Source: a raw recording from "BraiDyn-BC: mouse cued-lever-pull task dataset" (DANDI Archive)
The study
A database of 25 mice filmed by wide-field calcium imaging over 15 sessions while learning to pull a lever with the right forelimb within 1 s of a tone, and hold it, for water. Rest and sensory-stimulation recordings were also made.

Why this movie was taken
It is one of many routine session recordings, collected to relate cortex-wide activity to movement and learning; the excerpt was not chosen for its content. Female VGluT1-Cre::Ai162 mouse VG1-GC#99, awake, head-fixed, training day 3. GCaMP6s in excitatory neurons reports population activity through intact skull, not single cells. Olfactory bulbs top, visual cortex bottom, left hemisphere left. Left panel: blue-excited fluorescence, fixed contrast. Right panel: blue minus violet dF/F, brighter = more active, baseline each pixel's 25th percentile in the clip, -9.6% (black) to +36.2% (white); some vessel signal may remain. 199 frames, about 0.3 s each (9 raw frames averaged), 0-59.4 s; spatial scale not recorded. Tones with successful pulls: 3.8, 36.4 s; water: 4.0, 36.6 s. Many other pulls occur without a tone; longest pulling bouts 4.0-8.9, 12.4-16.5, 36.6-42.8 s; longest licking 4.0-8.4, 36.7-45.7 s. Load-sensor movement is highest at about 16-18 and 44-52 s.

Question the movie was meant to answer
Does cortical activity change around tones, pulls, licking and body movement, and if so where and when?

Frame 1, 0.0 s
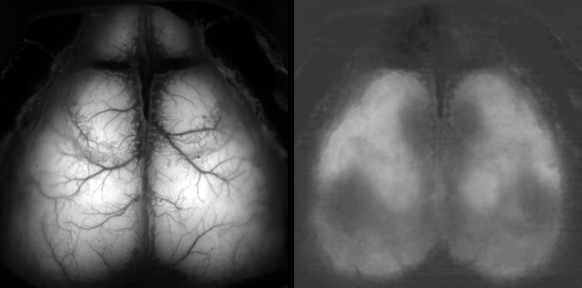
The system is the dorsal cortex of an awake mouse: paired motor, somatosensory, and visual territories behind the olfactory bulbs, linked by thalamic and callosal connections. Excitatory neurons admit calcium when they fire. GCaMP6s binds it and brightens, then fades over roughly a second, so each region reports smoothed population activity, including dendrites and axons, rather than single spikes. Blood absorbs light too, and the violet subtraction removes most, though not all, of that vascular contribution. In other mouse work, licking and limb movements engage frontal and sensorimotor cortex and often spread widely. Here the test is whether tones, pulls, licks, and body movement each recruit distinct regions, at an early stage of learning.

The cortex is already active, 3.8 s before the first tone, and a lever pull is recorded right at 0 s. Anterior frontal cortex and the anterolateral sensorimotor strip are about 20% above baseline in both hemispheres, as is a rounded parasagittal patch, probably hindlimb or trunk somatosensory cortex. Medial frontal cortex and a posterolateral zone, probably including barrel cortex, are only about 5-8% up, and visual cortex is intermediate. This near-symmetric pattern suits an uncued pull in progress or just ending, although one frame cannot separate the pull from posture or arousal.

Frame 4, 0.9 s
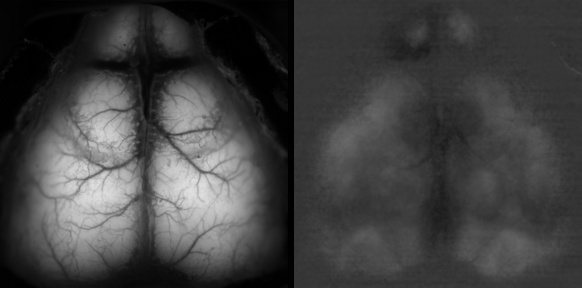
The cortex-wide excitatory drive ends here, well before the first tone, as the uncued pull recorded at 0 s stops. Sensorimotor activity holds through 0.3 s, even rising slightly in the parasagittal somatosensory patches, then collapses in both hemispheres from about 20% to 5% or less above baseline by 0.9 s. A fall this quick is about as fast as GCaMP6s can clear, so firing probably dropped sharply within a few hundred milliseconds. The bilateral synchrony suggests a shared influence; the end of the pull is the likeliest, and a dip in arousal, which is not measured, could add to it.

Visual cortex falls less, leaving its posterior patches among the most active territories. The olfactory bulbs brighten from 0.3 s and peak at 0.6 s, while the cortex falls, which argues against simple dimming of the light; mitral and tufted cells may be responding to sniffing. Medial posterior cortex, probably retrosplenial, ends lowest, but the midline sinus and its veins darken too, so leftover blood signal probably exaggerates that dip.

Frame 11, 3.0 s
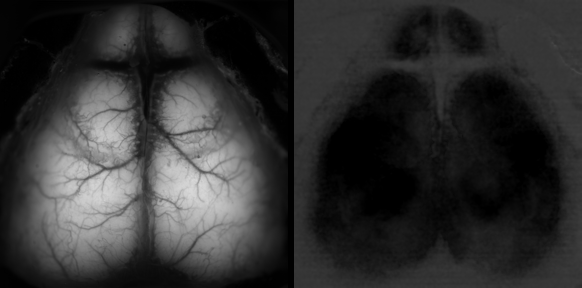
The cortex has moved from merely ending its earlier activity to a low state across both hemispheres, just before the first tone, while the load sensor registers little body movement. Sensorimotor and lateral areas drop below baseline by 1.2-1.5 s, while visual cortex holds near baseline until about 2.1 s and then falls. The olfactory bulbs also sink, slipping below baseline from about 1.2 s and more deeply by 1.8 s.

The decline is uneven. Medial frontal cortex starts to recover at 1.8 s, and at 2.1 s nearly the whole cortex lifts back toward baseline in both hemispheres before sinking again from 2.4 to 3.0 s. The lowest territories, left somatosensory and adjoining parietal cortex and the lateral sensorimotor strip, reach the display floor, so their true depth is hidden; right limb-trunk cortex is less affected. Reduced movement or arousal probably withdraws shared excitatory drive. Leftward depth could suggest reduced right-forelimb input, but that is a guess. Blood volume rising after the earlier activity could exaggerate the dip if incompletely corrected. No rise anticipates the tone yet.

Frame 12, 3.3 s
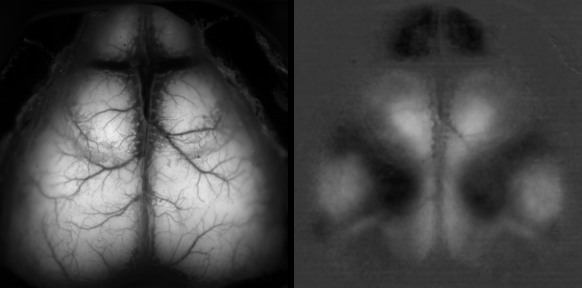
A selective network of excitatory neurons switches on across both hemispheres within one 0.3 s step that ends about 0.2 s before the tone, so the tone did not trigger it, provided the event and imaging clocks agree to that precision. Medial frontal cortex, probably secondary motor and adjoining whisker motor cortex, rises most, from 6% below to nearly 20% above baseline. A rounded lateral patch, probably barrel cortex, and a midline strip, probably retrosplenial cortex, rise with it. Raw fluorescence also brightens in medial frontal cortex, which supports a true calcium increase.

The parasagittal somatosensory areas stay below baseline, as do the olfactory bulbs, so this is not general arousal lifting everything. It is nearly the reverse of the opening pattern, when limb and trunk areas were high while medial frontal cortex and the posterolateral zone were lower. Barrel and frontal motor areas are reciprocally connected, and stimulating the whisker pad of this mouse under anaesthesia activates both, so a whisker movement is plausible, though whiskers are not shown. No pull or lick is recorded and body movement is low, so if this is preparation it precedes any measured action; the near symmetry does not favour the right forelimb.

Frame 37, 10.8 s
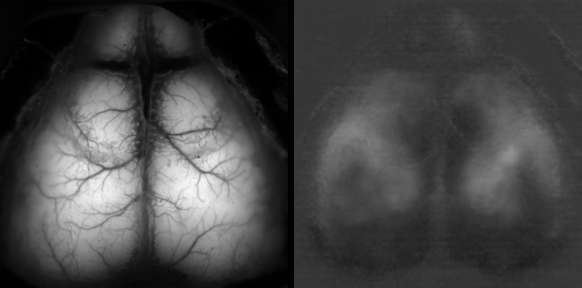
The cortex switches from the pre-tone medial frontal and barrel pattern, already fading at 3.6 s, to a movement-and-licking pattern. Anterior frontal cortex jumps at 3.9 s, and by 4.5 s, just after tone, pull, water and first licks, anterior frontal and anterolateral cortex are about 20% above baseline on both sides, probably tongue-jaw motor and orofacial sensory areas. Left visual cortex rises much more than right through 5.1 s. These events lie too close together to separate, and the midline sinus and veins flash as licking starts, so some blood signal remains.

Through 5.7-8.4 s, parasagittal limb-trunk cortex becomes the strongest territory while medial frontal and probable barrel cortex stay comparatively low. The right side leads, at about 22% against 11% around 6 s, and the left partly catches up, so this is not simply drive from the right forelimb; posture, hindlimb or trunk feedback probably contributes. The pattern resembles the opening frames.

Between 8.4 and 9.6 s, as licking and pulling end, limb-trunk activity collapses, but the anterolateral strip persists. By 10.5-10.8 s limb-trunk and anterolateral cortex have partly recovered around a short uncued pull with licks at 10.0-10.5 s, so a small movement without a tone engages the same territories weakly.

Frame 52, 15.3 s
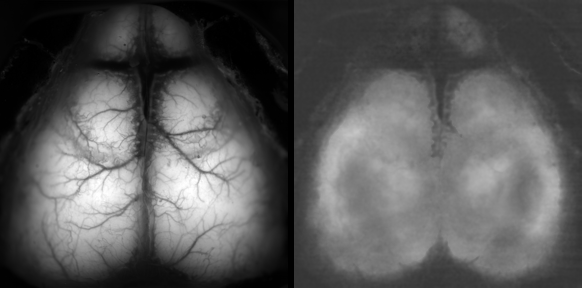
The cortex recruits its sensorimotor pattern again without a tone or water, so neither is needed to produce it. Excitatory activity first falls below baseline in both hemispheres, lowest at 11.7 s. At 12.0 s, before the uncued pull starts at 12.4 s, medial frontal cortex lifts slightly ahead of lateral and limb areas, a faint echo of the burst before the first tone. Anterior frontal and anterolateral cortex rise at 12.6 s, and limb-trunk cortex follows by 13.2 s. This holds to 14.4 s, while medial frontal and probable barrel cortex stay low, much as during the rewarded bout. Licks are recorded only at 12.5-13.3 s, so the later part does not depend on licking; pulling and its postural and sensory feedback probably sustain it. The near symmetry again argues against right-forelimb drive alone.

By 15.3 s medial frontal, retrosplenial, visual and much of probable barrel cortex have joined, leaving only the medial part of the barrel area somewhat lower. Such spread suggests arousal or whole-body effort on top of the pull, perhaps building toward the strong body movement at 16-18 s. The area outside the brain does not brighten, which argues against a lighting change, but imperfect blood correction could add to this broad rise.

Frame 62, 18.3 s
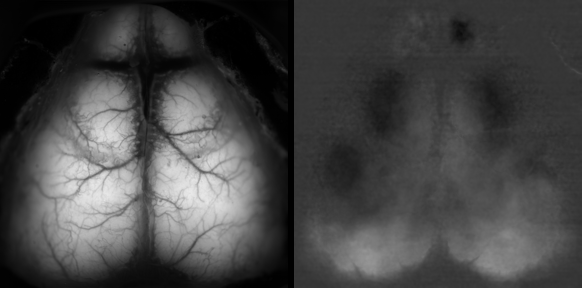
The cortex shifts its drive from front to back as strong body movement builds to its 16-18 s peak. Anterior frontal and anterolateral activity has already dropped by 15.9 s, before the pulling bout ends at 16.5 s, so that fall is not simply release of the lever. Limb-trunk cortex stays active until 17.7 s, after pulling, which favours posture and whole-body feedback over lever contact alone. Visual cortex starts climbing at 15.3-15.6 s and reaches the clip's display ceiling on the left by 16.8-17.7 s. In other mouse work, locomotion and arousal raise visual cortical activity, so a similar modulation is plausible here, though eye movements or changing visual input could contribute.

The olfactory bulbs rise alongside, perhaps through faster sniffing. Meanwhile frontolateral cortex sinks 3-4% below baseline, and small lateral foci just in front of the barrel area, probably orofacial cortex, fall to near baseline, so the state is not uniform excitation and suits a mouse that is moving but not licking; lingering blood signal may deepen these dips. By 18.3 s, as strong movement ends, nearly everything collapses, leaving visual cortex modestly active, much as after the opening episode.

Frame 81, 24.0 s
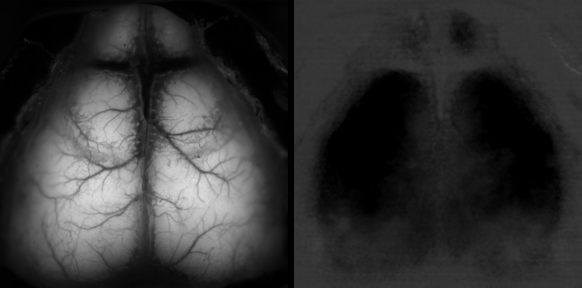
Excitatory activity swings between broad recruitment and withdrawal twice, each time around a short uncued pull with licks, so small movements without a tone or reward are enough to engage much of the cortex. Activity spreads by 19.2 s, just after a pull at 19.0 s and licks from 19.1 s, but the midline sinus and veins flash as licking starts, so blood signal inflates that rise. By 20.1 s vessels fade while anterolateral and limb-trunk cortex strengthen and probable barrel cortex stays lower, the familiar movement pattern. Cortex collapses by 21.0 s, after licking ends, and partly recovers at 21.6-22.2 s with a second pull and licks at 21.8-22.1 s.

Small paired posterolateral foci emerge by 22.8 s and stand alone at 23.1 s, perhaps at the barrel-visual border. The olfactory bulbs, chiefly the left, remain active from 20.1 to about 23.1 s through these swings, suggesting drive partly independent of cortex, such as sniffing.

By 24.0 s frontal and lateral sensorimotor cortex reaches the display floor bilaterally, less so medial and visual areas. Synchronized quieting between movements is plausible, although residual blood signal could deepen it. Its near symmetry weakens my earlier right-forelimb explanation for the pre-tone dip.

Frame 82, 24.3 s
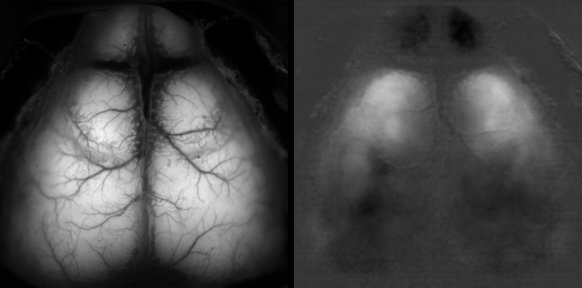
Excitatory neurons in frontal and anterolateral cortex flip from deep quiet to strong firing within one 0.3 s step, in both hemispheres, as an uncued pull and licks begin at 24.5 s. Anterior frontal territory at the display floor at 24.0 s is now more than 20% above baseline, and raw fluorescence also brightens by a similar amount. A rise this fast and regional favours calcium entry over slower blood-volume change, although faint vessel edges coincide with a very slight tissue shift.

Recruitment is selective: medial frontal cortex rises only modestly, while limb-trunk, parietal and visual areas remain near or just below baseline. It therefore resembles the anterior part of the rewarded-bout pattern and differs from the medial frontal burst at 3.3 s. Frontal motor cortex leading as the tongue, jaw and forelimb start to move fits a motor command ahead of body feedback, but the step straddles movement onset, so command and earliest feedback cannot be separated. Near symmetry does not single out right-forelimb drive.

The olfactory bulbs, already below baseline by 23.7-24.0 s, sink a little further, so their earlier sustained activity has ended and they do not share this onset.

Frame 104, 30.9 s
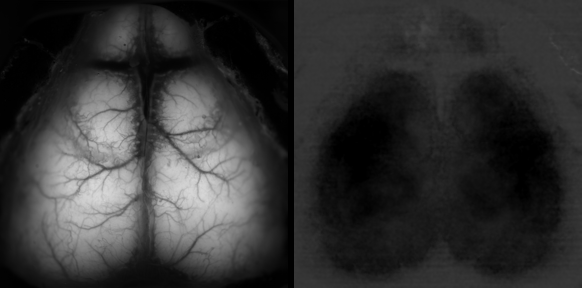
The cortex runs through the same sequence twice, frontal recruitment, broad sensorimotor activity, then bilateral quiet, each time with an uncued pull and licks (24.5-25.4 and 27.7-29.1 s). From the frontal burst, excitation spreads by 25.5 s into limb-trunk and visual cortex, sparing medial frontal and probable barrel areas, and collapses almost to the display floor by 26.4 s, about a second after the movement stops. Between the two, at 26.7-27.3 s, medial frontal cortex and left barrel and visual cortex lift faintly while lateral cortex stays suppressed, before any pull. Frontal cortex leads again at 27.6 s, more weakly, while limb-trunk cortex is still suppressed. That cortex becomes strongest at 28.8-29.1 s, when load-sensor movement is high, and, with the anterolateral strip, outlasts frontal activity at 29.7 s before quiet returns by 30.3-30.9 s.

This repetition supports motor areas being recruited at movement onset and body feedback following. A front-to-back spread through cortical and thalamic connections could add to it. Raw fluorescence rises and falls in step, supporting calcium changes, although blood may deepen the troughs.

The olfactory bulbs brighten with the broad phases and fade later, especially on the left, as if sniffing accompanies each movement.

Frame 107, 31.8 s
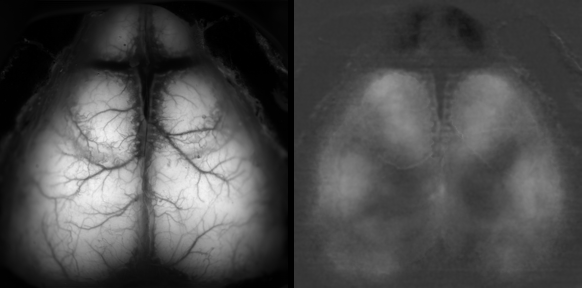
The excitatory network of medial frontal and probable barrel cortex switches on again in both hemispheres, this time just before an uncued pull. Paired medial frontal foci, probably secondary or whisker motor cortex, emerge first at 31.2 s while lateral cortex is still suppressed, about half a second before the pull at 31.8 s and licks at 31.9 s. Probable barrel cortex joins by 31.5 s, and by 31.8 s activity reaches anterior frontal, midline and, weakly, visual cortex. Limb-trunk and parietal areas lag near baseline, and the olfactory bulbs stay below it.

This repeats the 3.3 s pattern more than four seconds before the next tone, so it is not specific to the moment before a tone; both times it arose when body movement was low and a pull followed within a second. Movement preparation is therefore plausible. The frontal lead also fits motor cortex engaging before whisker feedback, as in self-generated whisking, but spontaneous coupling could produce it too, and medial frontal cortex also started from a shallower trough. Faint bright vessels at 31.8 s mark the start of licking and suggest a small blood signal.

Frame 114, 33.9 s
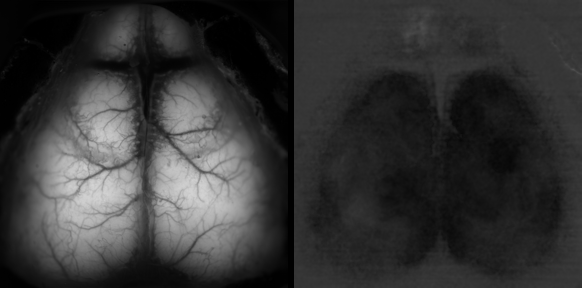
The excitatory network hands over from medial frontal and probable barrel cortex to anterolateral and limb-trunk cortex during an uncued pull (31.8-32.4 s) with licks until 32.8 s, then quiets in both hemispheres, all before the second tone. At 32.1 s activity is widespread, but bright vessels and midline sinus at the start of licking mean blood signal inflates it. Medial frontal cortex is already fading, and by 32.7-33.0 s it and probable barrel cortex are lower while paired limb-trunk areas and the anterolateral strip are strong. Lateral sensorimotor cortex lingers at 33.3 s, half a second after the last licks, then nearly all cortex falls 3-7% below baseline by 33.9 s. Raw fluorescence dims too, supporting a real calcium fall, though blood could deepen it.

The olfactory bulbs rise from 32.7 s and outlast cortex, so they join late rather than share the onset. The medial frontal burst thus led into the familiar movement sequence. Preparation or whisking, followed by pull, lick and body feedback and then sniffing, could explain this order, as could spontaneous spread followed by synchronized quieting.

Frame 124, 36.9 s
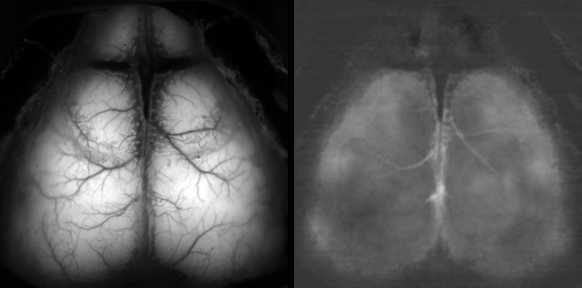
Excitatory cortex passes from deep quiet through weak medial frontal recruitment into broad bilateral activation around the second rewarded pull. Medial frontal cortex is spared from the trough by 34.8 s and stands out at 35.4 s, still near baseline, while lateral cortex sits at the display floor. By 36.0 s anterior frontal and left probable barrel cortex have joined, each only a few percent above baseline, while limb-trunk cortex stays suppressed. This largely holds at 36.3 s, just before the tone, so the tone did not start it. The layout echoes 3.3 s at a fraction of its strength, and the similar burst at 31.2 s preceded an uncued pull, so a link to the coming movement fits better than one to the tone; whisking or spontaneous frontal drive remains plausible.

By 36.9 s nearly all cortex has risen, most in anterior and lateral sensorimotor areas, as at 4.5 s. A far-lateral focus, probably auditory cortex, also stands out, more on the left, as a tone response might, though none did after the first tone. Tone, pull, water and licking fall within about 0.3 s, so their contributions cannot be separated. Bright vessels and midline sinus mean blood signal inflates the spread. The olfactory bulbs, low since 34.8 s, recover only to baseline, so they do not share the surge.

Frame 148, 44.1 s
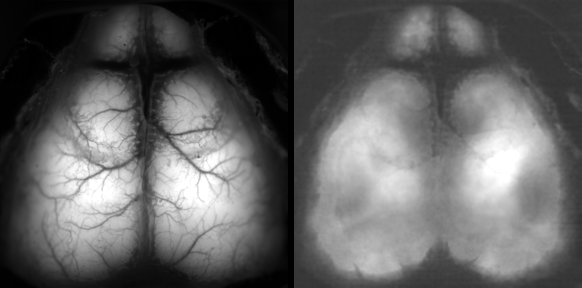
Excitatory cortex settles into the sustained pull-and-lick pattern, sags, then surges as pulling ends and strong body movement builds. By 38.1 s medial frontal, left probable barrel and visual cortex have dropped, while paired lateral foci, probably orofacial or forelimb sensory cortex, stand out. Limb-trunk cortex strengthens through 39.3 s, about 21% on the right against 11% on the left, again opposite to what right-forelimb drive alone predicts. The anterolateral strip and limb-trunk patches persist but weaken to their lowest at 42.3 s, while pulling and licking continue, so the ongoing movements do not hold activity constant.

Activity climbs again from 42.6-42.9 s, as pulling stops at 42.8 s, and by 44.1 s is far stronger and broader, reaching the display ceiling in right limb-trunk cortex and recruiting visual cortex. Whole-body effort, postural feedback and arousal are likelier drivers than the lever. Unlike at 16-18 s, anterolateral cortex stays high, perhaps because licking continues. Raw brightening without bright vessels at 44.1 s supports real calcium entry. The olfactory bulbs, active since about 37.8 s, intensify too, consistent with sniffing.

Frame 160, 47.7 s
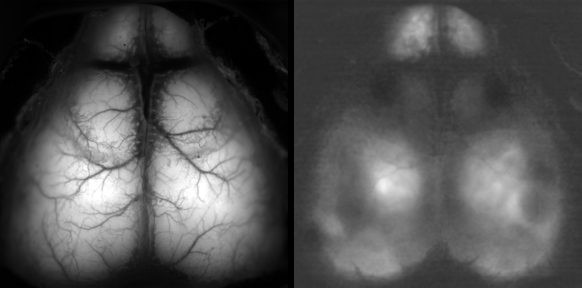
Excitatory drive moves between body representations while strong body movement continues, so the load on the body does not map onto one fixed cortical pattern. By 44.4-44.7 s lateral sensorimotor cortex peaks on both sides and probable barrel cortex, lower at 44.1 s, joins it. Frontal and limb-trunk areas then fall, leaving paired lateral foci, probably whisker or orofacial sensory cortex, and visual cortex at 45.9 s.

By 46.5 s the relationship has flipped: the lateral foci fade just after licking ends at 45.7 s, and limb-trunk cortex re-emerges with a brief pull at 46.1 s, then narrows by 47.7 s to a compact left focus and a broader right patch. Ending orofacial input and renewed forelimb, hindlimb or trunk feedback could explain this, although whisking and posture are not shown; anterior frontal cortex is not re-engaged by this pull, unlike earlier pulls made with licking. Frontolateral cortex slips slightly below baseline, as at 16-18 s but less deeply; here the fall follows the end of licking, weakly supporting licking as its earlier support. The olfactory bulbs stay high through every switch, consistent with sustained sniffing.

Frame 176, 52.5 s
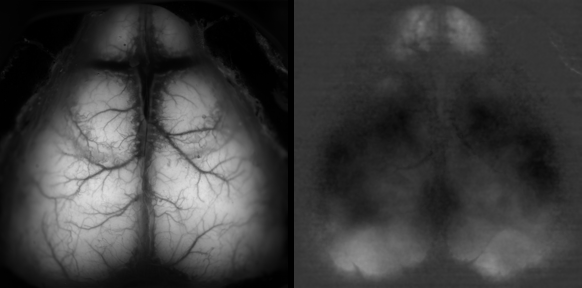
Excitatory drive stays in limb-trunk cortex through most of the strong body movement, then passes to visual cortex before both hemispheres quiet. Paired limb-trunk patches, with the compact left focus, persist from 47.7 s to beyond 50.1 s, through pulls at 47.8-48.5 and 49.8-51.2 s and the gap between them, fitting sustained postural or hindlimb feedback rather than the pulls alone. No licks are recorded, and these pulls do not bring back the strong anterior frontal and anterolateral pattern. Frontolateral cortex recovers only slightly by 48.6-50.1 s, so some of its dip has causes other than the end of licking.

From 50.4 to 51.0 s medial frontal, posterolateral and visual territories join. At 51.6 s limb-trunk activity is fading, small lateral foci at the probable orofacial site fall to baseline, and visual cortex is strongest. This repeats the late phase at 16-18 s, so strong movement with arousal probably favours visual cortex, though visual input could contribute.

Around the listed end of strong movement, nearly all cortex collapses by 52.5 s, sparing visual cortex as at 0.9 and 18.3 s. Raw fluorescence dims too, though blood may deepen the trough. The olfactory bulbs weaken but remain active, so sniffing-related drive may outlast the movement.

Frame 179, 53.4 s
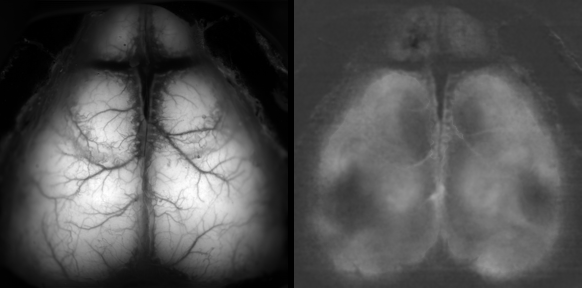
Excitatory cortex re-engages its sensorimotor pattern in both hemispheres within a second of the quiet, as the mouse makes an uncued pull at 52.8-53.5 s with licks from 53.0 s; strong body movement is over and there is no tone or water. The trough starts to fill by 52.8 s. By 53.1 s anterior frontal, anterolateral and limb-trunk cortex rise together, strengthening by 53.4 s, while medial frontal and probable barrel cortex stay low. Raw fluorescence brightens too, but the bright midline sinus and veins at the start of licking mean blood signal inflates the spread.

Collapse followed by a vessel-tinged rebound also occurred at 18.3-19.2 s, after the first strong movement and again with a short pull and licks, so renewed movement explains both better than a spontaneous rebound, which could still contribute. Frontal cortex does not clearly lead limb-trunk cortex here, so the front-to-limb order is not fixed.

The olfactory bulbs fall to near baseline, with a left patch below it, as cortex surges, so sniffing-like drive again separates from the onset of cortical recruitment.

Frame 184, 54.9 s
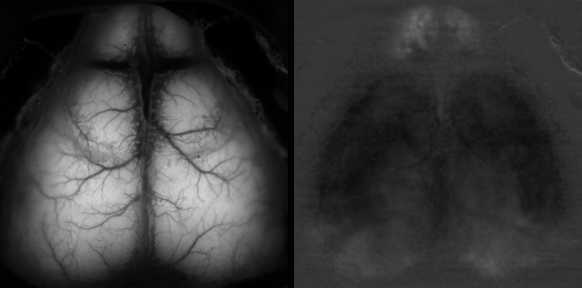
Excitatory drive contracts onto limb-trunk cortex and then withdraws from nearly all of both hemispheres, after the pull and licks stop at about 53.5 s. By 53.7 s the vessels and midline sinus have faded while paired limb-trunk patches strengthen, so real calcium entry probably underlies much of the rebound. Anterior frontal and anterolateral cortex weaken first, clearly by 54.3 s. Limb-trunk cortex peaks at 54.0 s, is the last sensorimotor territory above baseline at 54.6 s, and is gone by 54.9 s, about 1.4 s after the pull ended. Frontal cortex did not lead at onset, but this staggered ending repeats 29.7-30.9 s and fits motor drive stopping before body feedback, perhaps from posture settling after the pull.

Frontal and lateral cortex sinks deepest, sparing visual cortex slightly. Raw fluorescence dims too, supporting reduced firing, although blood may deepen the trough.

The olfactory bulbs rise from 53.7 s, peak around 54.3 s and outlast cortex, more on the left. They joined this episode late, as at 33.0 s, possibly through sniffing that follows movement.

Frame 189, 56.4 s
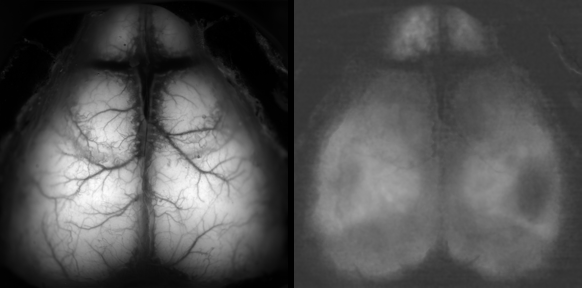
Excitatory cortex runs the frontal-to-limb sequence again, with a brief uncued pull and licks at 55.3-55.6 s and no tone or water. Paired anterior frontal foci, probably motor cortex, lift first at 55.2 s, as the pull begins, while lateral cortex is still deeply suppressed. The anterolateral strip and limb-trunk cortex follow by 55.5-55.8 s; the bright midline sinus at 55.5 s shows brief blood signal as licking starts, but it fades while activity persists. By 56.1 s, half a second after the pull, frontal drive is waning and compact limb-trunk patches dominate both sides. This order fits a motor command followed by body feedback, as at 24.3-30.9 s, though a front-to-back spread within cortex could look the same.

At 56.4 s activity broadens again, more in left somatosensory and parietal cortex, as load-sensor movement rises to about twice the session mean. Probable barrel cortex partly fills on the left but stays low on the right. The left bias would suit input from the right side of the body, but the pull is already over. The olfactory bulbs dim during frontal onset, then brighten on both sides by 56.4 s, again joining late, possibly with sniffing.

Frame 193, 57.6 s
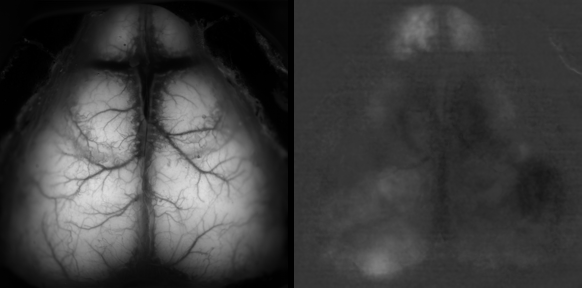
Excitatory drive becomes strongly one-sided before the cortex quiets, during body movement averaging twice the session mean but with no pull or lick. At 56.7 s left lateral somatosensory cortex, including the probable barrel area, surges to about 26% while its right counterpart stays near 10%; earlier asymmetry mostly ran the other way, in right limb-trunk cortex during the rewarded bouts. Very slight tissue movement marks vessel edges then, but it would not explain so regional an asymmetry. By 57.0 s this activity is fading and a compact focus appears in left posterior visual cortex, without a matching right one.

Touch on the right whiskers or face, followed by a stimulus in the right visual field, could explain the order, for example a paw passing the face, though neither is shown. Stimulating the right whisker pad of this mouse under anaesthesia drives the same left lateral territory, so right whisker input is likelier than right-forelimb input.

Frontal cortex sinks below baseline on both sides by 57.3 s and partly refills by 57.6 s, when the left visual focus persists, a faint left limb-trunk patch lingers, and right barrel cortex is lowest. The olfactory bulbs again outlast most of cortex, more on the left.

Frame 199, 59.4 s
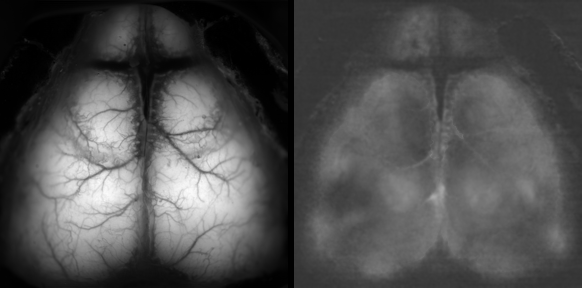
Excitatory drive passes from the left visual focus to paired posterolateral foci, then re-enters the sensorimotor sequence as the clip ends. The foci appear at 58.2 s, stand out at 58.5 s while frontal and lateral cortex sinks, and weaken by 58.8-59.1 s without vanishing. White noise given to this mouse under anaesthesia activates paired foci at the same far-lateral place, so auditory cortex is the likeliest source; the foci at 23.1 s lay nearer the midline and are probably a different area. No tone, answered or missed, is logged here, so an incidental sound or the mouse's own movement, which also engages auditory cortex in other work (PMC13326863), may be responsible.

At 59.1 s an anterior frontal and anterolateral arc rises as an uncued pull and licks begin, while both probable barrel areas stay low. By 59.4 s activity is broad and limb-trunk patches emerge, but bright veins and sinus, seen whenever licking starts, mean blood signal inflates it. The olfactory bulbs, stronger on the left, stay modestly active rather than joining this surge.

